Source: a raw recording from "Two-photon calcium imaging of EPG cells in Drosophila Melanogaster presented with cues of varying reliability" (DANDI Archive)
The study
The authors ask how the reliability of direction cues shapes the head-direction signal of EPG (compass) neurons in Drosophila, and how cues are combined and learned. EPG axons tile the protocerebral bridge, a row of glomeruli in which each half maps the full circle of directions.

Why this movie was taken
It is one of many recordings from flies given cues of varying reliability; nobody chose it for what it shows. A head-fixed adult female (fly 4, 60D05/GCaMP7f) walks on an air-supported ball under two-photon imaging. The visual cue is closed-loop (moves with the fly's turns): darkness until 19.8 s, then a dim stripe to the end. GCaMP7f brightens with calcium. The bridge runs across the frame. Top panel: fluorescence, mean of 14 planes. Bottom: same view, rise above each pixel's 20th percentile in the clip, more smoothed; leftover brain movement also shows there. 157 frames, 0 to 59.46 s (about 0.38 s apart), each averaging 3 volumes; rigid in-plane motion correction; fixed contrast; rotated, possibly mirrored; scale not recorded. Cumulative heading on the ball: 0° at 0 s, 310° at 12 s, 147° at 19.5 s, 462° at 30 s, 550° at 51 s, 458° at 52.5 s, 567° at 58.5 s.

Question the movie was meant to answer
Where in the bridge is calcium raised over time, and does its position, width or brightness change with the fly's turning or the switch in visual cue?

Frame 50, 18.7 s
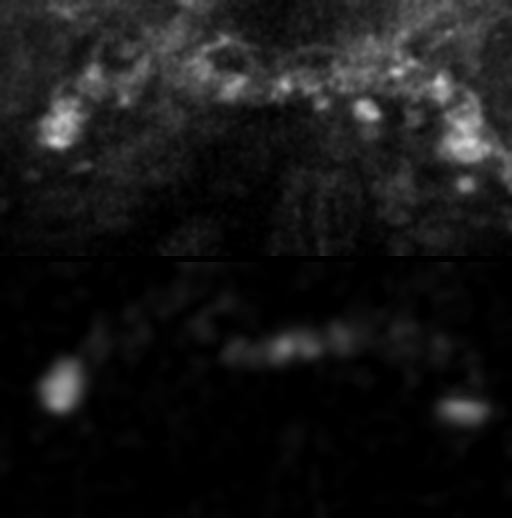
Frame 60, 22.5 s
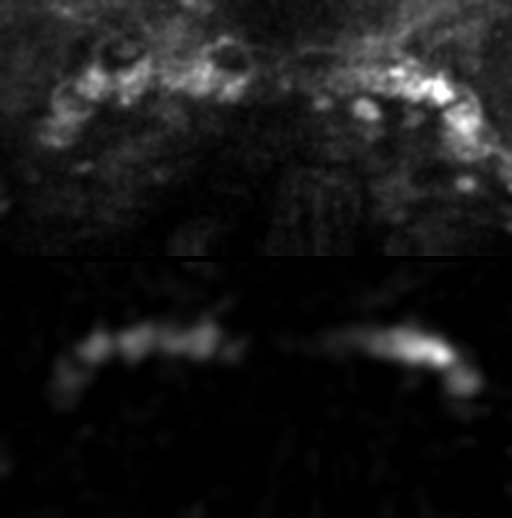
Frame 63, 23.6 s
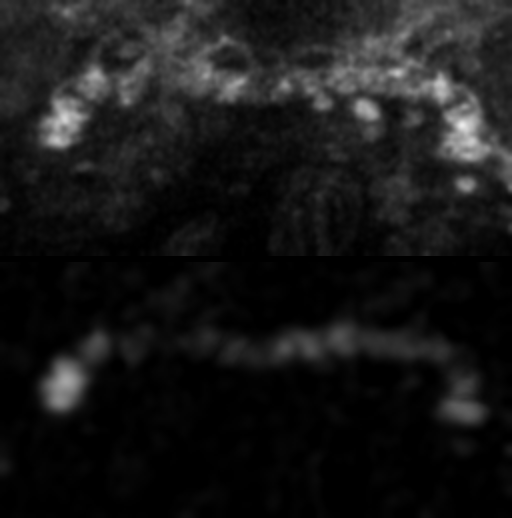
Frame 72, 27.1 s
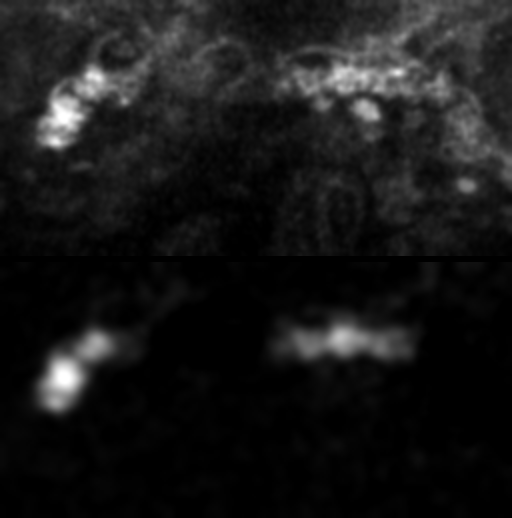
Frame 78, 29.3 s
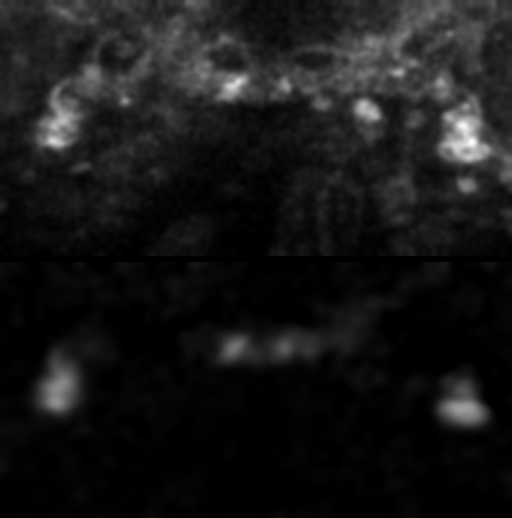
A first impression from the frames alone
The bump flattens over the whole bridge and re-forms; its endpoints fit a short forward step although intermediate frames look like a half-circle backward move. Seen: at 22.5 s calcium sits in the outer bend of one half and broadly across the other. At 23.6 s nearly every glomerulus carries weak signal, with both tips, the inner axons and the bend lit together. By 25.2 s there is one peak per half in the 0 s glomeruli. Known: a single-bump ring network with broad inhibition should show a bump sliding through neighbours, not the whole ring lit at once. Inference: heading goes 302, 274, 355 degrees (22.5, 24, 25.5 s), a net forward turn. On the ring the final site lies a modest forward step from the 22.5 s site, so the backward path in the notes may be apparent. The estimate could have collapsed and re-formed at an updated place (a jump), or a fast to-and-fro turn could be smeared by averaging three volumes and by GCaMP7f decay.

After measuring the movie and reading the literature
The fly compass briefly loses its single peak
For about three seconds the fly's internal compass had no single peak of activity but weak signal nearly all the way round, and the peak then returned elsewhere; whether it jumped there or was blurred by fast turning cannot be settled from this movie.

What could not be tested comes first. Each frame averages three volumes and all planes, and heading is known only every 1.5 s. The averaging could by itself make a quickly moving peak look like activity everywhere. Single volumes with full-rate ball data would decide, and they are not in these files.

EPG neurons normally carry one peak on a ring that stands for heading, seen once in each half of the bridge. Between 22.1 and 24.8 s that peak was lost: vector strength fell from a median of 0.57 to 0.13-0.29 and then recovered. Both halves showed it, static spots and background did not move, and mean signal did not fall. One bump of the usual shape fits every other frame of the clip, except four at 56.8-57.9 s. A similar loss occurs in fly 1, giving three events in two of five usable flies.

The form is less certain. In the first event two bumps of ordinary shape, one fading and one growing, describe the frames best and predict the other bridge half best (error 0.75, against 1.21 for a smeared sweep and 1.36 for a bump on a raised floor). Several results weaken this. Two bumps win slightly in ordinary frames too. In frames 63-64 the activity joins the two sites on one side, and the decoded direction passes backward in order. In the second event a raised floor does equally well, and in fly 1 the peak returns close to where it was. So the cross-fade is favoured in one of three events.

The reader's geometry needs correcting: the peak moved about 119° forward, or 241° back, while heading changed by 53°. That is not a short step matching the turn.

Fast turning remains open. With 0.4 s calcium decay the first event needs swings of 270° at 540°/s or more, but the second needs only 360°/s, and slower decay relaxes both. My decay estimate favours about 0.5 s but is biased short. Sampled heading reverses at both events.

I put a jump at 45%, blurred turning at 30%, true loss of tuning at 20% and artefact at 5%. The cause, including the dim stripe, is untested. The source paper links weak cues to wider bumps and drops time points that one bump fits poorly. Jumps with old and new bumps overlapping are described for imposed shifts (PMC9286743); only the unprompted setting would be new.

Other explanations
1. Fast turning blurred by 3-volume averaging and calcium decay, about 30%. Event 1 needs, at 0.4 s decay, to-and-fro swings of 270° at 540°/s or more for 3 s; event 2's four frames need only 360°/s. At 0.7 s decay, 270°/s swings give 8 bad frames and one 360° turn at 200°/s gives 4; at 1.0 s decay a slow full turn gives 5-7. My decay estimate of about 0.5 s comes from the fastest falls in the movie, a choice biased toward short values, so 0.7 s is not firmly excluded. The 1.5 s heading samples do not show such turns but cannot exclude them.
2. Real transient broadening or loss of tuning, then re-formation, about 20%. Worse than two bumps in event 1 (1.36 against 0.75), equal in event 2, and closer to what fly 1 shows by eye.
3. Imaging artefact, about 5%. In-plane movement, saturation and duplicates are excluded; z-motion is untested, though both halves change together.

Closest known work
PMC9286743 (passages opened), nearest: a fly ring attractor model in which stimulation far from the bump makes a new bump emerge before the old one disappears, changing from shift to jump near 90°; it says Seelig & Jayaraman 2015 and Kim et al. 2017 saw similar effects. Same: old and new sites overlap, large angle. Differs: imposed stimulus. Left as new, if real: an episode with no imposed cue shift.
PMC10060160 (passages opened): mouse head-direction network gain varies in cue conflict and predicts realignment speed. Differs: mouse, global gain; here mean signal does not fall.
PMC5440168 (passages opened): EPG bump and vector strength in darkness, slow shifts from heading; no such episode in the passages read.
PMC9729112 (passages opened): EPG bump amplitude and rotational speed; not this event.
PMC12321575 (passages opened): source paper, above.
PMC4704792: tried, not available. Kim et al. 2017: not opened.

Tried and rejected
In-plane motion, saturation and duplicated frames: excluded. Deconvolution at 0.4 s: frames 59, 60 and 63 rise above R2 0.5, while 61, 62, 64-66 and 150-153 stay below, so decay explains part of event 1 only. Offset change in event 1 is about +100° from interpolated heading, and the later offset lies back in the range of 0-18 s, so it may be a return after a slip. Offset change in event 2 is dropped: heading ends at 58.5 s, was held constant beyond that, and the bump was still moving. Fly 3 was dropped as noise. Nine literature searches found no unprompted cross-fade, but they match only open titles and abstracts.

